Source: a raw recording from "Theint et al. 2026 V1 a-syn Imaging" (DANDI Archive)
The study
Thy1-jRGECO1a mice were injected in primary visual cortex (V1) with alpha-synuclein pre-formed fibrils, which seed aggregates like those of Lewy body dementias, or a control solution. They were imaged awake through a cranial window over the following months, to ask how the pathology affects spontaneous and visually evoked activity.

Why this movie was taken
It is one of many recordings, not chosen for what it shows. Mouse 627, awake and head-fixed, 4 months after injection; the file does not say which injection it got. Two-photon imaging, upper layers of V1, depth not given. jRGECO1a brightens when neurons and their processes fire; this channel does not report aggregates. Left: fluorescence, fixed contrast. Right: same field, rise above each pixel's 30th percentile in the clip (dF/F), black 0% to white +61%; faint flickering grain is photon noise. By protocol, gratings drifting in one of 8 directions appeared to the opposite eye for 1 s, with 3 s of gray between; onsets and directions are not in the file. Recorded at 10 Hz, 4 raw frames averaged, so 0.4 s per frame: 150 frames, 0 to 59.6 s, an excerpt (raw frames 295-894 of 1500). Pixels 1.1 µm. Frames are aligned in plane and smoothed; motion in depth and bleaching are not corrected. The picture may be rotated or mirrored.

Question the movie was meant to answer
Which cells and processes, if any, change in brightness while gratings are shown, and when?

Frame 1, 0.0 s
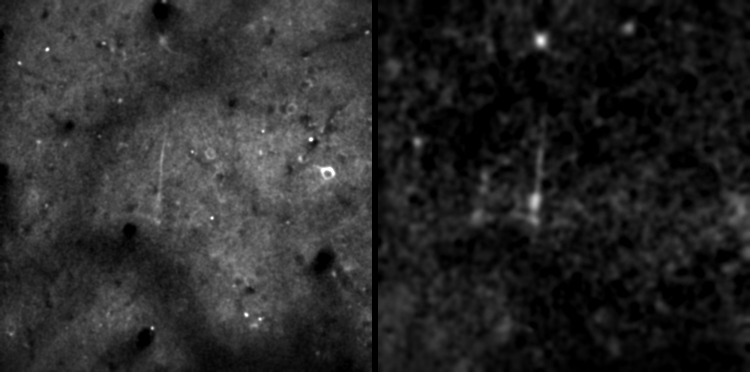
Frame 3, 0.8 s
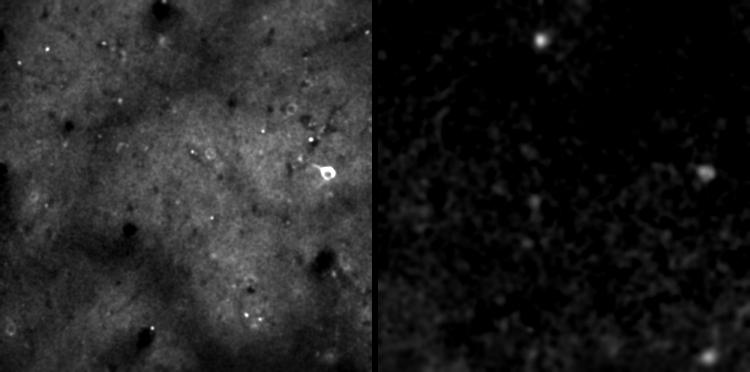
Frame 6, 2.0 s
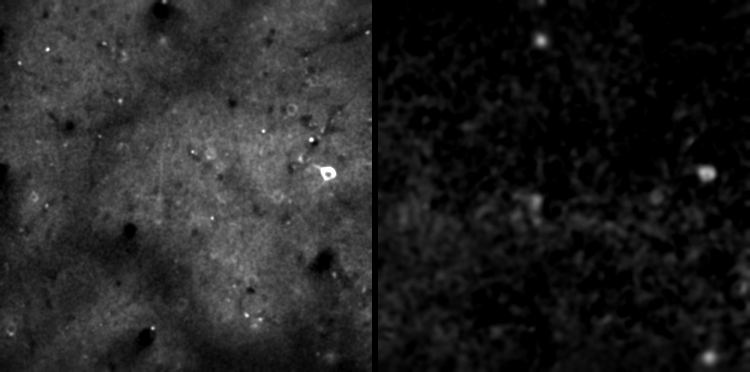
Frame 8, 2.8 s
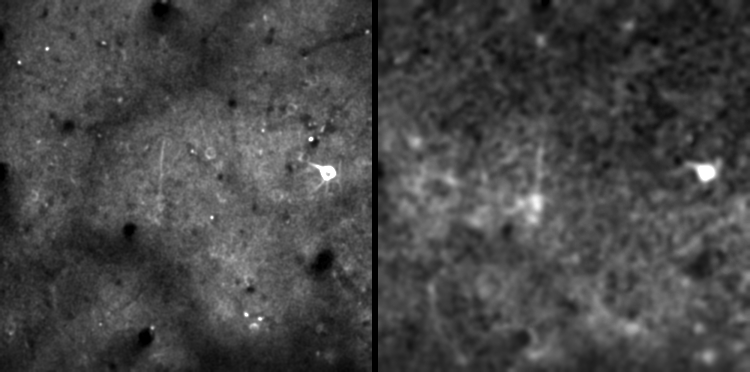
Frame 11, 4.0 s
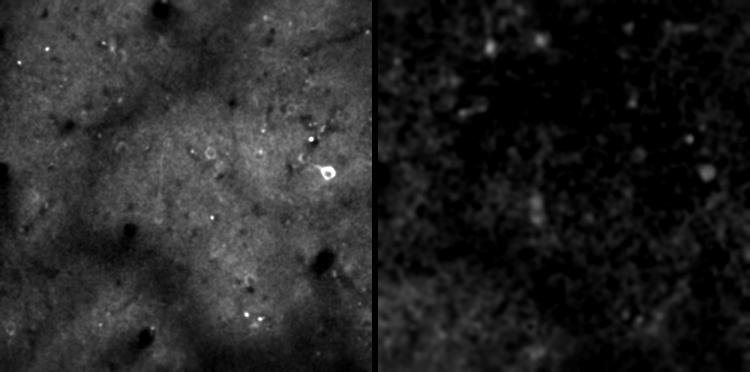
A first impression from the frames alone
Whole activity patterns, not just one cell, seem to recur after about 32 s, including between gratings. The summary based the 32 s repeat on the triangular soma. The sheets show several frame pairs 32.0-32.4 s apart that share cells. 27.2 and 59.6 s share the brightest neuron, the same cluster soma and a dimmer spot beside it. 25.2 and 57.6 s share three cells (next finding). 18.4 and 50.8 s share the brightest neuron and the same compact cell near the top edge. 16.8 and 49.2 s share a patch left of the cluster and a small element at its edge. 0.0 and 32.0 s share the vessel spot and the long neurite's swelling. 8.4 and 40.8 s share the brightest neuron and, faintly, the vessel spot. 15.2 s (clear) and 47.6 s (very faint) share the triangular soma. If real, this fits eight directions shown in a fixed order, so direction tuning could be recovered without a log, and 'spontaneous' activity between gratings would depend partly on stimulus order. Some pairs fail: 2.0/34.0, 4.0/36.0, 11.6/44.0 and 22.4/54.8 s look different. The comparison was made by eye on selected frames, so chance and selection are serious concerns.

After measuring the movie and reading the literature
Grating responses may repeat every 32 s
In two of five recordings made during gratings, patterns of brain-cell activity in the grating-response phase resembled those 32 seconds earlier more than at other delays, as a fixed order of eight gratings would give, but three recordings did not show it and the order of the gratings is not in the files.

Cells in visual cortex often prefer one grating direction. If eight directions came every 4 s in a fixed order, activity patterns would return every 32 s. The first reader saw this in selected frames, even between gratings. The deciding tests, the stimulus log and the full 1500 raw frames, could not be run, so the cause is untested.

Responses to the gratings are clear. Here 25 of 60 regions are locked to the 4 s cycle, and 16-31 of 60 in four other grating movies, but 3 of 60 in the same mouse facing a black screen.

The 32 s recurrence is found in 2 of 5 grating movies. I removed each region's mean 4 s response and slow drift, took the phase of strongest response, and shuffled trial order. In this movie 32 s is the best of nine lags with 60, 120 and 200 regions, p=0.074, 0.001 and 0.002; in mouse 967 p=0.005, 0.002 and below 0.0005. In 432, 649 and a second recording of this mouse it is absent (p=0.13-0.88), as in the spontaneous movie. The second recording's response phase was poorly defined, and simulations show that unreliable responses would hide a fixed order, so these absences weigh little but do count.

Other measurements went against it. Baseline-subtracted trial vectors gave p=0.23-0.41; 25 regions gave p=0.56; single regions matched at 32 s no more than chance, 4 of 60. The triangular cell's 32 s partners match twice and fail twice. Having tried several analyses, I treat the small p values as optimistic.

Of the reader's seven pairs, three are clear (0.0/32.0, 25.2/57.6, 15.2/47.6), and 27.2 s best matches 59.2 s. But 57.6 s resembles 19.2 s as much as 25.2 s, so co-active groups also recur at other intervals.

The claim about activity between gratings is not supported: 2 s away from the response phase p=0.14-0.82 here and 0.68-0.94 in 967, with isolated windows near 0.04. Onsets are unknown, so 'between gratings' cannot be fixed exactly.

Averaging four raw frames and the display could not make this: the black-screen movie was processed alike and shows neither effect. The 60 s excerpt, though, leaves only 6-7 trial pairs per movie, the main weakness.

I put a fixed order at 45% and randomised directions with chance repeats about the same. The record gives no order and the paper could not be opened. Similar population vectors for repeated directions are known (PMC4040453); only the inference about this dataset's stimulus order would be new, a fact about protocol.

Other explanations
1. Randomised or block-randomised directions, with two excerpts that happen to repeat: about 45%. For: 3 of 5 movies without it, only 6-7 trial pairs per movie, pipeline dependence. Against: same best lag in two mice. The simulated test gave no false positive in 125 block-random runs, on one background movie.

2. One shared but non-repeating random list in all recordings. Under 10%. This movie and 967 start 30 raw frames apart, and their trial-similarity matrices correlate (r=0.31-0.32, p=0.002-0.004, 14-15 trials), but trial shifts of -3, 4 and 5 do as well or nearly, so this is not specific.

3. Inter-grating activity depends on stimulus order: about 5%. In the window 2 s away p=0.14-0.82 here and 0.68-0.94 in 967. Against my reading: one of ten single-phase windows gave p=0.046, and 627's second recording gave p=0.04 away from its response window with 60 ROIs, not with 120 or 200. Exact onsets are unknown, and slow decay would carry evoked signal into gray.

4. Co-active groups recurring irregularly: probably contributes. 57.6 s matches 19.2 s (r=0.41) as well as 25.2 s (0.40) (frames viewed).

5. Processing artefact: below 5%. The spontaneous movie, processed alike, shows neither rhythm nor recurrence.

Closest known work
Nearest opened: PMC4040453, mouse V1, 10 repeats of 8 drifting directions with a gray interval; population vectors decode direction, limited by trial-to-trial reliability. Same: repeated directions give similar population vectors. Differs: anaesthetised, OGB, stimuli known. What is left as new is only an inference about this dataset's stimulus order.

PMC10849505 (opened): mice shown fixed grating sequences have temporally specific V1 activity in gray periods between sequences. Same: order-related activity between stimuli. Differs: fast trained four-element sequences; here no such activity was found.

PMC10684504 (opened): repeated passive exposure to one grating raises the similarity of evoked and spontaneous activity. Differs: one orientation, eight days.

PMC7728401 (not opened, abstract): separates evoked from spontaneous calcium activity with slow indicators.

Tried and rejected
- My first reading, that the 32 s pairs are chance and selection (about 75%), was dropped after checks.
- Lag curve with cycle kept: 32 s tallest (0.106), but 12, 16, 20 s close.
- Cycle removed without detrending: drift dominates, p=0.47.
- Baseline-subtracted trial vectors: no excess in this movie or 967.
- Ten three-frame windows: family p=0.032 here, 0.011 in 967, 0.12-0.94 in the others; some windows wrap across a trial edge (output cut at the end), corrected in a check. A check returned nothing.
- Leave-one-ROI-out: not one cell.
- Simulation of the pooled test: fixed order detected in 0% of runs at 40% reliability, 44% with 30% of ROIs at 60%, 100% with half at 80%, so absence in three movies is weak evidence.
- Trial matrices across mice: not shift-specific.
- ROIs are local peaks, not verified as separate cells.

